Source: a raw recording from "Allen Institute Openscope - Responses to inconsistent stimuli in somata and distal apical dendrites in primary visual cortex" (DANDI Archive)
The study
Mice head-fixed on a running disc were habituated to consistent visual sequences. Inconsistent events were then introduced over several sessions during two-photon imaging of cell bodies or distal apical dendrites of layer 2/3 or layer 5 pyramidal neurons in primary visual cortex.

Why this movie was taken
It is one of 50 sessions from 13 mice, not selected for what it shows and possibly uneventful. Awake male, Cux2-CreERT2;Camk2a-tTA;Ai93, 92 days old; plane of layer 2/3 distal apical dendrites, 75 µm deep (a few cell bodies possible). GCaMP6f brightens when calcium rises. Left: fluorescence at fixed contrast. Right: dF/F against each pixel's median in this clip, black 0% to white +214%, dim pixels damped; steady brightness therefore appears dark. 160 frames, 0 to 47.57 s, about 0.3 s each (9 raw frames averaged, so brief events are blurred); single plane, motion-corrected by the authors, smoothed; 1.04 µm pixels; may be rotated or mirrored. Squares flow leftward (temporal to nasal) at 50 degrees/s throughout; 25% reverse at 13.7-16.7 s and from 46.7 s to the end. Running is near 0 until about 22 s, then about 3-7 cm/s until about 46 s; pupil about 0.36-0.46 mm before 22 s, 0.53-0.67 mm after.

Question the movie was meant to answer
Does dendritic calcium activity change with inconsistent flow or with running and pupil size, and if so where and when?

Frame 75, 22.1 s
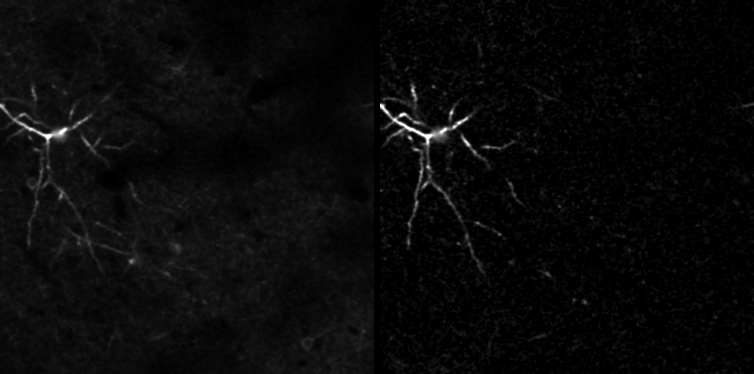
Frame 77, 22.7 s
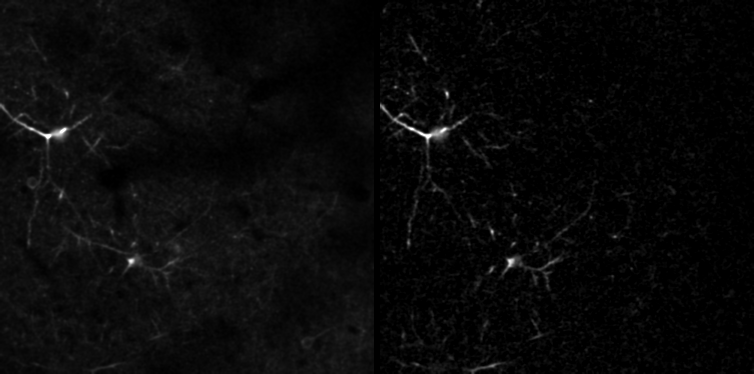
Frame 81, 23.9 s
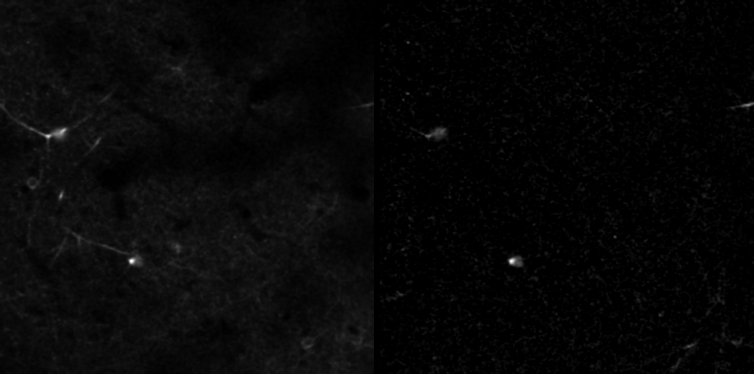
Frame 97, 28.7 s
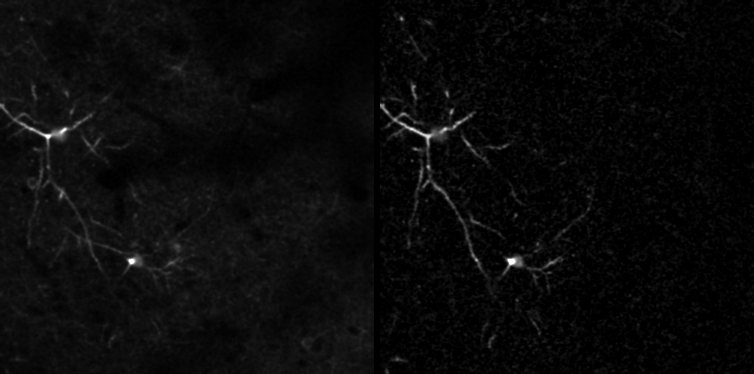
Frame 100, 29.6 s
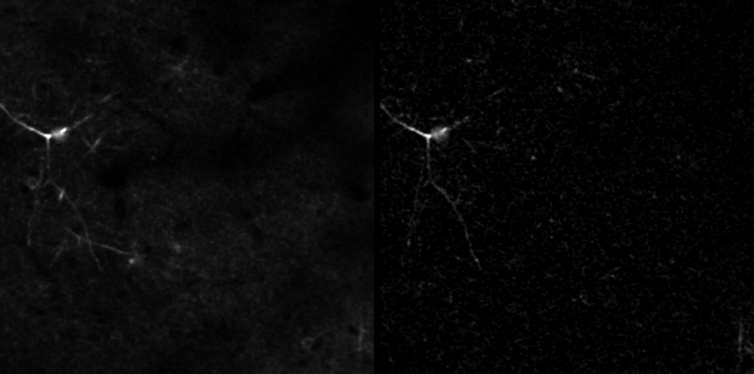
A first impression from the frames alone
Sister daughter branches swap which one carries or keeps more calcium, event by event. In the event at 28.7 s the daughter descending toward the second tuft is clearly brighter than its sister, and at 29.6 s it is the one still visible. After the 22.1 s event the other daughter lasts longer: its far end is still lit at 22.7 s and faintly at 23.0 s, when the shared stem has largely faded. In the weak event at 36.5 s only that other daughter is recruited. A fixed difference in thickness or clearance would give the same order every time. A swap suggests branch-level weighting of otherwise tuft-wide events, by local synaptic input, dendritic inhibition or branch spikes added to back-propagating spikes (inference). The notes cover branch sparing only in small events, not a reversal between large ones.

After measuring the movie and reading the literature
One dendrite branch outshines its neighbour, just once
In one mouse visual-cortex neuron, one of two dendrite branches became about twice as bright as its neighbour in a single large event out of six, although in the other five it was about equal or dimmer; a local boost in that branch is likely, but a small change of imaging depth was not ruled out.

The test this claim most needs, branch ratios over the whole unaveraged session with a depth estimate, could not be run. A partial substitute leaned against it: the distal right branch was brightest at rest before the event that favoured it and dimmest before the event that disfavoured it.

The neuron at the left of the field lights its whole tuft strongly six times. Two long branches descend, one toward the second tuft (right) and one to its left. The first reader saw them exchange rank. In 5 of 6 large events right/left lies between 0.69 and 0.96 at the tuft peak, several of them near ties by other measures; at 28.7 s it is 1.97±0.10. Sixty displaced path pairs never approached the difference. The excess begins after the fork and is largest distally, while the left branch and several others are weaker than usual and the right side twig rises little. So one outlying event is seen, rather than a swap event by event.

Persistence does not swap. The left branch usually keeps a larger fraction of its peak two frames on, in 5 of 5 events by tuft peak and 4 of 5 by its own peak. The 36.5 s left-only event is one weak frame.

A depth change is the main rival. Resting brightness changed 1.6-fold against 4.6-fold for the distal event ratio. Dividing by it leaves 28.7 s at about 2.5, with the other five between 0.8 and 1.3, and nearly removes the opposite lean at 22.1 s. Landmarks and static texture are steady. Another cell's process is less likely: width and centre are unchanged, and the second cell was equally bright at 10.8 s with an ordinary ratio. Averaging blurs timing but not the order.

Best reading: branch-level physiology in that one event (about 0.6). Amplification, variable spike invasion and inhibition elsewhere are all untested, as is any tie to running or flow. The pair may not be true sisters, since the left branch lines up with a process beside the stem.

The other four movies offer no comparable fork test; the second cell here shows no reversal.

The passages read in the two source papers do not report it. The nearest opened paper, Kerlin 2019, shows branch-compartmentalised amplitudes in motor cortex and leaves room for local modulation of global events. Francioni 2019 found V1 layer 5 siblings highly correlated, and variable back-propagation into tuft branches is known. What remains new is a single V1 layer 2/3 example.

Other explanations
1. Depth or tilt change (about 0.22). For: right distal rest 4.0 before 22.1 s and 6.4 before 28.7 s, a rank agreement with the event ratio of about 0.8 over six events, two sharing one baseline; running. Against: rest changes 1.6-fold while the distal event ratio changes 4.6-fold (0.52 to 2.39); left rest was also up before 28.7 s (6.8, 3.8) and left did not gain; the highest left distal rest (8.1 before 14.4 s) brought no large left gain; landmarks, correlation and shifts steady. Rest may also contain weak residual activity, and is a faint signal, so this does not exclude depth.
2. Another cell's process on the same line (about 0.10). For: distal weighting; the second cell fires at 28.7 s. Against: it was equally bright at 10.8 s (123 against 122) with an ordinary ratio; width and centre unchanged; its strong events at fr 51 and 78 give right distal 2.5 and 0.9; no right-distal event above 3 SD in 84 quiet frames.
3. Weaker event invading thin branches less (about 0.05). May explain 36.5 s; not 28.7 s, where left and several others fell below usual while right distal rose.
4. Fixed geometry, noise or saturation (about 0.03). Against: shifted-path null; unsaturated daughters.
Separate anatomical caveat (about 0.4 that they are not sisters): the left branch lines up with a beaded process beside the stem, and the fork's left twig only appears to join it. At 28.7 s that twig was +0.29 and left -0.5.

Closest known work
Nearest: PMC6821494 (opened at search terms), Kerlin 2019, motor cortex L2/3 and L5, awake: most dendritic events coincide with global ones, task-related amplitudes are compartmentalised by branching, branch-specific persistence follows multi-branch events. It says low independent rates do not preclude local amplitude modulation during global events. Left as new: one V1 example in which peak order of two named branches reverses in a large event.
PMC6974354 (opened), Francioni 2019, V1 L5, awake: sibling tuft branches r=0.92; about 3% branch-specific transients, limited to the smallest. Differs: L5, detection rather than amplitude ratio.
PMC13050696 (opened), review: trial-to-trial 'flickering' of back-propagation into tuft branches, citing Short 2017 (not opened; 57 of 127 neurons). Same: branches vary between trials. Differs: somatic current injection, mainly L5 and CA1.
PMC8979587 (opened), Landau 2022, L2/3 patch recordings: sister branches differ in spike-evoked calcium because of branch structure; low-calcium branches need local synaptic input. Differs: a stable difference, not a change between events.
PMC13612898, L5 premotor tuft spikes with selective input (abstract only).

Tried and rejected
First motion script failed on a library argument (only its baseline table ran) and was rerun. Ratios against one side branch exaggerated the excess, because that branch was itself low at 28.7 s; replaced by residuals against the tuft median. Wide-maximum profiles mix neighbouring structures; no numbers taken. 31.1 s leans right (right 4.0, 3.2; left 1.9, 1.4) but is too weak to count. 'par' has poor background subtraction beside the stem; not used. My earlier statement that left persists longer in every event depended on peak alignment (4 of 5 by own peak), and 22.1 s is no longer used as an opposite case because resting correction nearly removes it.
COULD PROCESSING PRODUCE IT? The 9-frame averaging mixes spike number and onset, but affects both branches alike, and maxima and integrals agree. Fixed display contrast does not saturate the daughters. Smoothing does not change widths between events. The authors' in-plane registration cannot remove depth motion, which remains possible. The 48 s excerpt limits the sample to six large events; one unusual event in six gives no rate.

